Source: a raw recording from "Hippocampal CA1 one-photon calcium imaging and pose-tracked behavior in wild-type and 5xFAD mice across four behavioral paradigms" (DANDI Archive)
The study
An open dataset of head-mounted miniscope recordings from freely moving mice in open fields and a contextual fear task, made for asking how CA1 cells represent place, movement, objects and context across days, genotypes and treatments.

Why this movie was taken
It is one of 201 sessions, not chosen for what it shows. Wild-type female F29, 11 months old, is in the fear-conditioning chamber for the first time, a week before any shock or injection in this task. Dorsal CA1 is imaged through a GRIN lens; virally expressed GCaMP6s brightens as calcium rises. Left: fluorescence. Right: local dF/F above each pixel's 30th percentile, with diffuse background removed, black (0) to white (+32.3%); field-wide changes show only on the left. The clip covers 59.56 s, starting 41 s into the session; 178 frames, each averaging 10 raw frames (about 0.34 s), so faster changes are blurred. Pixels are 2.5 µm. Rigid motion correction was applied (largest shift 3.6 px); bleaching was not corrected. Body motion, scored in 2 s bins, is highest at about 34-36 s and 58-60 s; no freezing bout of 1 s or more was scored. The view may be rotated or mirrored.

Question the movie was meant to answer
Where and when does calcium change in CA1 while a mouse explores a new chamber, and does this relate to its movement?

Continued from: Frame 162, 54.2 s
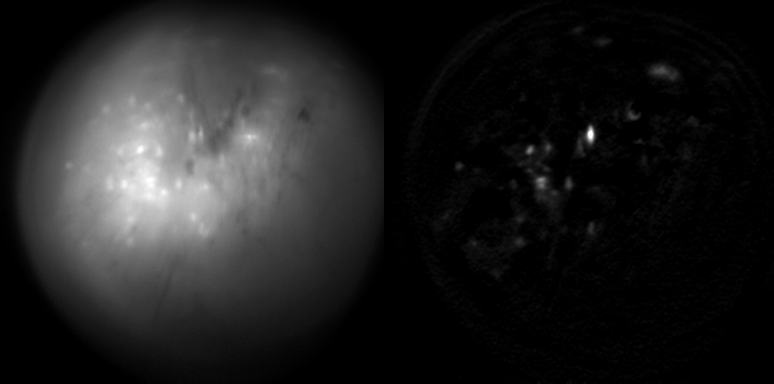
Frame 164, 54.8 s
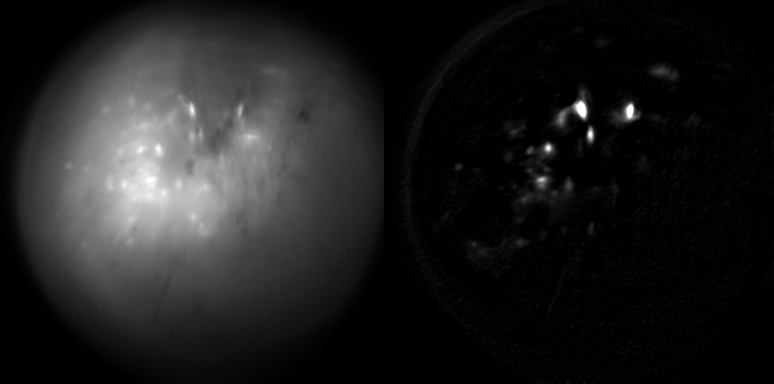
Two more CA1 neurons beside the vessel fork begin firing almost together, one along each arm. Both are absent or very weak at 54.2 s and already at the dF/F ceiling in their centres by 54.5 s, with clear matching spots in raw fluorescence, so near-simultaneous bursts under shared input are likely. The far-arm neuron also fired at 44.8 s. The near-arm one did not; its partner then was a different cell about 60 µm away, so the same pair is not simply repeating. Rim and lower-vessel signals strengthen by 54.8 s, so tissue movement may contribute, but it poorly explains such strong raw increases.

The near-arm neuron lights a curved limb as it fires, probably a dendrite or a neighbour. It lies about 35 µm from the arch-top soma, which stays dark, but on the arch's other limb as seen at the start, so it is probably the source of that limb and not the arch-top neuron returning.

In the cell-rich region recruitment is just as abrupt: a compact soma rises from weak at 54.2 s to nearly saturated at 54.8 s, a hazy neighbour strengthens with it, and the long-bright soma beside them fades after its brief return. All this precedes the final movement peak by over three seconds.

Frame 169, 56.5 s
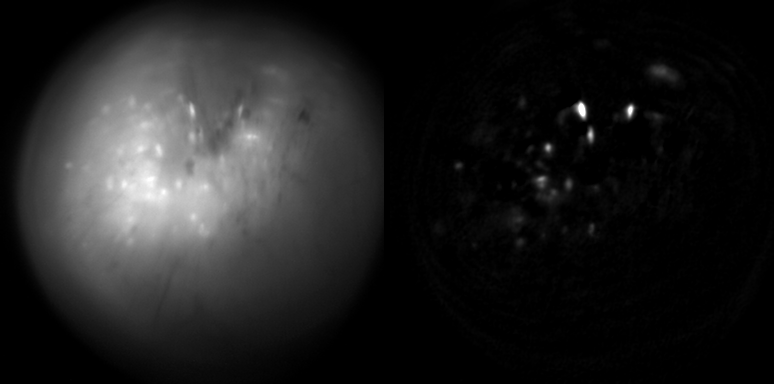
The two neurons that burst beside the vessel fork are now beginning to clear calcium, probably because their firing has slowed. Both somata keep saturated centres, but they narrow between 54.8 and 56.5 s, the one on the far arm more clearly, and the cell below the near-arm neuron dims gently. The near-arm neuron's curved limb fades steadily to a faint trace while its soma stays bright. That order repeats the arch-top neuron's decline and suits a thin dendrite clearing faster than the soma, though dwindling scatter could add to it. Rim signals largely vanish by 55.2 s while these somata persist, which further weakens tissue movement as the cause of their rise.

In the cell-rich region, the brighter soma fades slowly, and a haze below it thins into separate weak spots. The raw glow nevertheless rises, perhaps from neuropil or deeper cells, or from blood volume or focus. No strong new burst appears as the final movement peak approaches.

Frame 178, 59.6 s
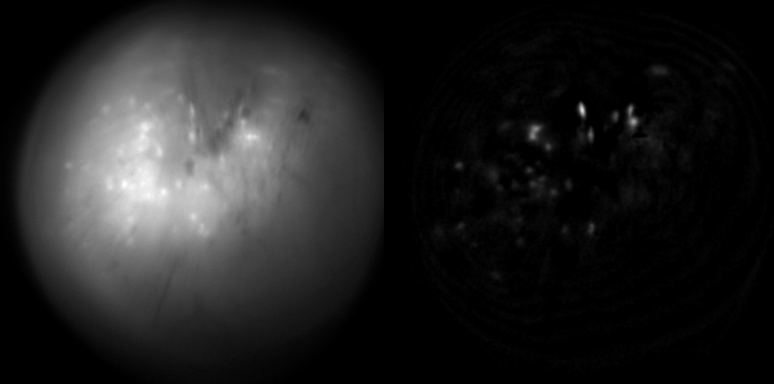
CA1 hands activity back to a neuron in the cell-rich region while the cells beside the vessel fork keep clearing calcium. The neuron that led the recruitment at 34.7 s fires again: it is visible by 57.2 s, strongest at 57.5-57.9 s with a matching raw spot, then fades, as after a short burst. Its first burst fell in the first movement peak, and this one comes as scored movement builds towards the second, but two bursts cannot establish that it follows movement. At 59.6 s its site becomes a double, elongated source, probably a neighbour joining in, though tissue shift could distort it.

The near-arm neuron leaves most of its saturation and its curved limb disappears, so the soma still outlasts the limb. The far-arm neuron dims faster. A spot appearing below it at 59.2-59.6 s sits beside a dark notch as rim signals strengthen, so movement of a bright cell against the vessel is as plausible as firing.

The raw glow brightens, but no strong, widespread recruitment of somata accompanies this movement peak. Across the minute, compact activity turns over among small groups of cells, several of which fire more than once, and its overall level does not follow movement. The diffuse glow does so moderately.

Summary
CA1 pyramidal cells fire sparsely, and GCaMP6s reports the calcium that enters with their spikes. In this unshocked mouse, activity passed among small groups of cells, several of which fired more than once. A neuron at the vessel fork rose within 0.7 s and decayed with a time constant near 2.6 s. The arch-top neuron climbed from about 6.1 s, stayed above the dF/F ceiling at its centre for about 19 s, and neared baseline only by 34.7 s, probably through repeated firing and slow clearance. A second soma stayed bright until about 17 s, faded, and briefly returned at 53.8 s. In the cell-rich region, neighbours rose in staggered fashion from 20.5 s, and again at 34.7-39.7 s and 43-51 s. Repeat bursts came from a neuron between the fork's arms (15.1 and 44.1 s), one beside the near arm (37.0 and 52.5 s), one on the far arm (44.8 and 54.5 s) and one in the cell-rich region (34.7 and 57.5 s). The near-arm neuron that fired at 54.5 s sits on the arch's other limb, so that limb was probably this cell, and the arch-top neuron did not return.

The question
The movie partly answers it. Where and when is fairly clear: calcium rises in discrete somata around the vessel fork and in the cell-rich region, with diffuse glow around them. For movement, the two kinds of signal differ. The field-wide raw glow rose and fell with scored movement (rank correlation 0.51 over 2 s bins), though only 0.29 once slow drift is removed. Five other recordings from this dataset gave 0.49-0.68. The glow could be neuropil and deeper cells, but blood volume also changes apparent fluorescence when mice move, even with a calcium-insensitive marker in cortex [PMC12119086]. The summed compact signal did not follow movement here (about zero; 0.29-0.47 in the others). Recruitment at 34.7-35.3 s coincided with one peak, but the 58-60 s peak brought nothing comparable, and the 20.5-21.9 s recruitment came in a quiet bin. One minute is too little to decide for single cells. Position was not shown, so place coding cannot be judged.

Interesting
1. The arch-top neuron held raised calcium for about 28 s and declined with a time constant of 11-12 s, against about 2-5 s for cells that burst briefly. It is not alone: the long-bright soma and a cell far across the vessel declined about as slowly. They could be interneurons, cells firing on at one location, or cells with slow calcium extrusion. The CAG promoter is not restricted to neurons, and labelled presumptive astrocytes in another study [PMC8426581], so glia are possible too. The duration is clear, the cause unknown. Cell-type labels, position tracking and electrophysiology or voltage imaging would separate these.

2. Processes cleared calcium before their somata. In three bursts of two neurons beside the near arm, measured in unsaturated raw fluorescence, the process had fallen to 15-33% of its peak rise when the soma still held about three quarters. One branch pattern returned with the same soma 15 s later. Saturation or soma scatter alone would not give this, so faster clearance from thin dendrites is likely; a neighbouring cell remains possible for the 54.5 s limb. Two-photon imaging of sparsely labelled cells would test it.

3. Cells in the cell-rich region repeatedly rose in turn, sometimes with diffuse glow. Shared input might recruit neighbours in sequence. Staggered activity is fairly secure, a fixed order is not. Viral expression of calcium indicators can itself produce slow calcium waves in CA1, 200-300 µm across and moving at 5-25 µm/s [PMC11265795]; these brief, mixed-order rises do not look like that, but it should be excluded. Source extraction, shuffled-timing controls across sessions and a haemodynamic control could test for repeating sequences and neuropil input, while silencing CA3 or entorhinal input could identify the drive.

